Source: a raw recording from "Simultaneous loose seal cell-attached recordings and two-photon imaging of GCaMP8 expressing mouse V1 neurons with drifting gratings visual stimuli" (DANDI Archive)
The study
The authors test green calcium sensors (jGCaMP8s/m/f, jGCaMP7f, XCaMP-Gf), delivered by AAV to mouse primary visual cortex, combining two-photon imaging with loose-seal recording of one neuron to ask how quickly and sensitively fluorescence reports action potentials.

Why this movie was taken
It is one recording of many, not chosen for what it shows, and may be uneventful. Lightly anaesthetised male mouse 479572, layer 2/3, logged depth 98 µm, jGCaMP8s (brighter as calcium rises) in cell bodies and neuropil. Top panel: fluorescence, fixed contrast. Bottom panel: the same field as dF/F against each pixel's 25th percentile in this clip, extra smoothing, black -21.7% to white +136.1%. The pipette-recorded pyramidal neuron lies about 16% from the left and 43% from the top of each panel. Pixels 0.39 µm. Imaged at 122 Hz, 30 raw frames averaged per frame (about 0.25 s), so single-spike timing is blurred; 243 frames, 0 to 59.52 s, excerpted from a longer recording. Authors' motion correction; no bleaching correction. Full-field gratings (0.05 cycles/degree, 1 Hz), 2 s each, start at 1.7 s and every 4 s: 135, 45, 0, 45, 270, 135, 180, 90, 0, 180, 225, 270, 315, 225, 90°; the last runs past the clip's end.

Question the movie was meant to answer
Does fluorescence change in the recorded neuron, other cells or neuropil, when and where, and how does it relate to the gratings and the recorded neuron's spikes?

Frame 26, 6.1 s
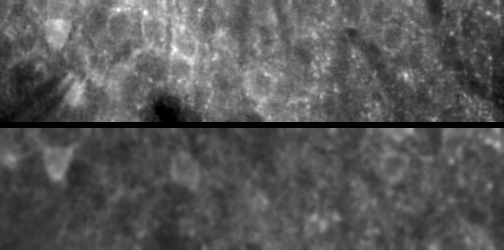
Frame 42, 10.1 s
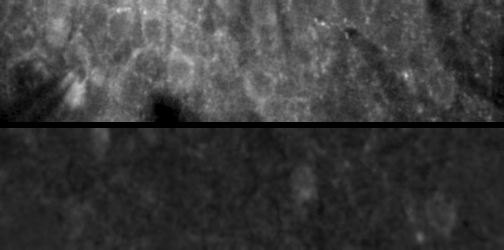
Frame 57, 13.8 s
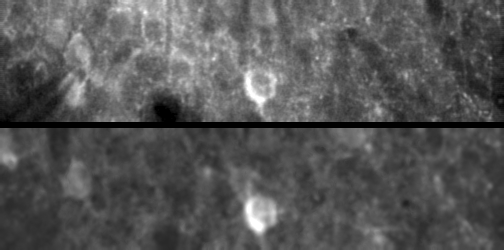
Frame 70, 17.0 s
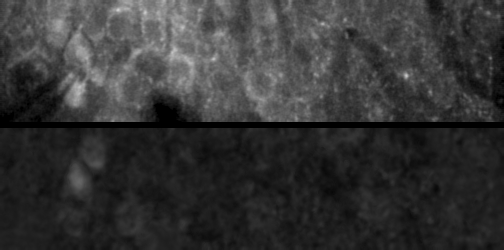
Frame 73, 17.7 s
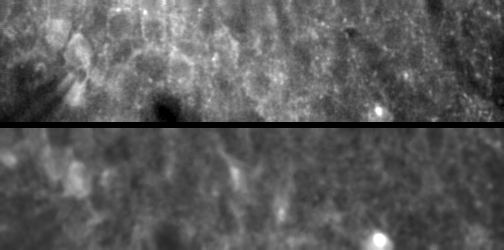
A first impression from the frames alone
One neuron bursts about every 8 s, in every second stimulus cycle. Activity at this site falls near 4.9, 13.3, 21.4, 29.0, 36.6, 45.3 and 52.9 s, so intervals are about 7.6 to 8.7 s. Each lies 0.9 to 1.7 s after a grating ends, in alternate 4 s cycles and after varied directions. It saturates at 21.4, 29.0, 37.4 and 45.7 s. In the skipped cycles only a weak signal is visible at this site (24.8 s). Field-wide bouts do occur in those cycles, so network state alone does not explain the skipping. Slow afterhyperpolarisation, synaptic depression or an intrinsic slow rhythm that happens to match twice the stimulus period could all do this (inference). The notes also mention upper-edge activity at 14.8 and 16.0 s that may belong to an adjacent soma, and the early events are weaker.

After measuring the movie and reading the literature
Neuron fires between gratings, often alternating in strength
In one lightly anaesthetised mouse, one visual-cortex neuron at the image edge lit up in 11 grey gaps between moving gratings and began no event during a grating, and its responses tended to be larger in every second gap, a pattern that could still be chance.

The test that would settle this, the remaining cycles of the recording and a period without gratings, could not be run. What follows rests on one cell and 14 cycles.

The neuron lies half outside the upper edge and sends a process downwards; it is not the ring-shaped soma just beneath. The reader's seven events are real. But the same soma also lights up at 9.1-9.6, 24.4-24.6 and 40.8 s, in cycles said to be skipped, and the 9.6 s event equals the accepted 13.3 s one. So 3 of 7 odd blanks contain clear events. What remains is an alternation in size: 7 of 7 even blanks exceed the following odd one and 5 of 6 the preceding, with one tie.

All 15 onsets, in 11 blanks, fall in grey, 0.34-1.70 s after a grating ends. The recorded neuron fires least in the 1-s phase bin wholly within gratings (5 of 180 spikes), and 38 of 57 ROIs here prefer blanks. I infer a cell active after gratings. Against it, neuropil shows no such preference, and circular shifts reproduce the blank fraction 6.6% of the time.

Is the alternation more than luck? The even/odd rank test gives p 0.0006-0.007 in 27 settings, and family-wise p is about 0.02 over 294 ROIs. Yet the pattern was picked by eye. Allowing other repeat periods, trend and lag-1, the cell's p is about 0.006, roughly 0.12 over 21 testable ROIs, and an ROI in another movie is more strongly patterned in some other way; neither half of the clip is significant alone. No other movie of five repeats it. I put it at about 40%.

Cause is untested. Four directions preceding both parities gave more in the even blank, 4 of 4, but 45 and 90 degrees came only before odd blanks. Odd events do not shrink after larger bursts (Spearman -0.08), against simple refractoriness. Neuropil and the recorded neuron do not alternate.

Clipping, averaging over 0.25 s and in-plane motion cannot make an 8 s alternation; excerpting 14 of about 40 cycles could have caught a chance run.

The source text, as searched, does not report this. The nearest opened paper is PMC4537103, late V1 responses after grating flashes, without alternation in the passages read. Post-stimulus activity is thus not new; only the unproven alternation in one cell is left.

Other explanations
1. Chance pattern in a variable blank-active cell: about 50%, the leading account of the alternation. For: post-hoc, n = 1, pattern-family p about 0.006 for the cell and about 0.12 over 21 testable ROIs, another ROI more patterned, halves not significant. Against: even/odd family-wise p 0.02, stable over 27 settings.
2. Slow afterhyperpolarisation or depletion: about 15%. For: such processes last long enough (PMC4224415). Against: odd event size is unrelated to the burst before (Spearman -0.08, p 0.87, n = 7); cycle 2, drive 0.48, is followed by silence.
3. Direction tuning with random order: about 15% as main cause. For: 90 and 45 precede only odd blanks, 0 and 315 only even. Against: the four shared directions, 4 of 4.
4. Free-running 8 s rhythm, period matching by luck: about 10%. For: 7.94-7.99 s, autocorrelation peak at 16 s. Against: no phase drift over 48 s; extra events between bursts. Not separable without unstimulated data.
5. Alternating network state: about 5%. Neuropil in blanks p 0.62; pipette spikes 70 even, 61 odd; 34 other blank-preferring ROIs 33.9 vs 26.8, a slight even excess, not tested.
6. Processing artefact: below 5%. 30-frame averaging blurs onsets by about 0.25 s, which could move only onsets near a grating edge (0.34 and 1.70 s are the closest) and cannot make an 8 s alternation; fixed contrast and clipping do not change the rank test; in-plane shift negligible; duplicated frames absent. Excerpting is the weak point: 14 of about 40 cycles could be a lucky run.

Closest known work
Nearest opened: PMC4537103 (passages). Awake mouse V1 layer 2/3; a brief grating flash gives a late response at 0.4-2 s. Same: layer, latency after the stimulus. Differs: not evident for flashes over 200 ms, awake, no alternation in the passages read. Left as new: only the alternate-cycle size difference in one cell, unproven; activity after a visual stimulus is not new.
PMC4224415 (opened, passages): ferret visual cortex slices plus some in vivo; about 30 s afterhyperpolarisation after 20 s firing. Same: slow loss of excitability possible. Differs: injected current, much longer firing, no alternate-cycle response.
PMC3504086 (opened, passages): mouse visual cortex, isoflurane; about 0.2 Hz burst-suppression rhythm in subiculum when deep. Same: anaesthetic, slow rhythm. Differs: population signal, deep anaesthesia, late visual component not tied to offset.
PMC5187367 and PMC7615995 (not opened; openings only): subharmonic or 1:2 entrainment. Same: response at twice the drive period. Differs: mass signals at many Hz.
PMC10060165 (source, opened): same data, other question.

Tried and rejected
Rejected: lower soma as source; 14.8-16 s as a strong odd burst of this cell; strict skipping (3 of 7 odd blanks active); graded refractoriness (Spearman -0.08). Tested and survived: neuropil subtraction 0, 0.8, 1.2, decay and threshold; clipping; in-plane shift. Measured against the reading: circular-shift 6.6%; halves p 0.086 and 0.057, pattern-family p about 0.006, more patterned ROI elsewhere, 4 ROIs equally blank-confined; neuropil without blank preference; similar autocorrelation in one other ROI. Corrections to my first version: 'field-wide' blank preference narrowed to 38 of 57 ROIs, and odds for the alternation lowered. Absence in most other ROIs is weak evidence, as they are too sparse. A check stopped midway and a check failed; their analyses were rerun in a check.

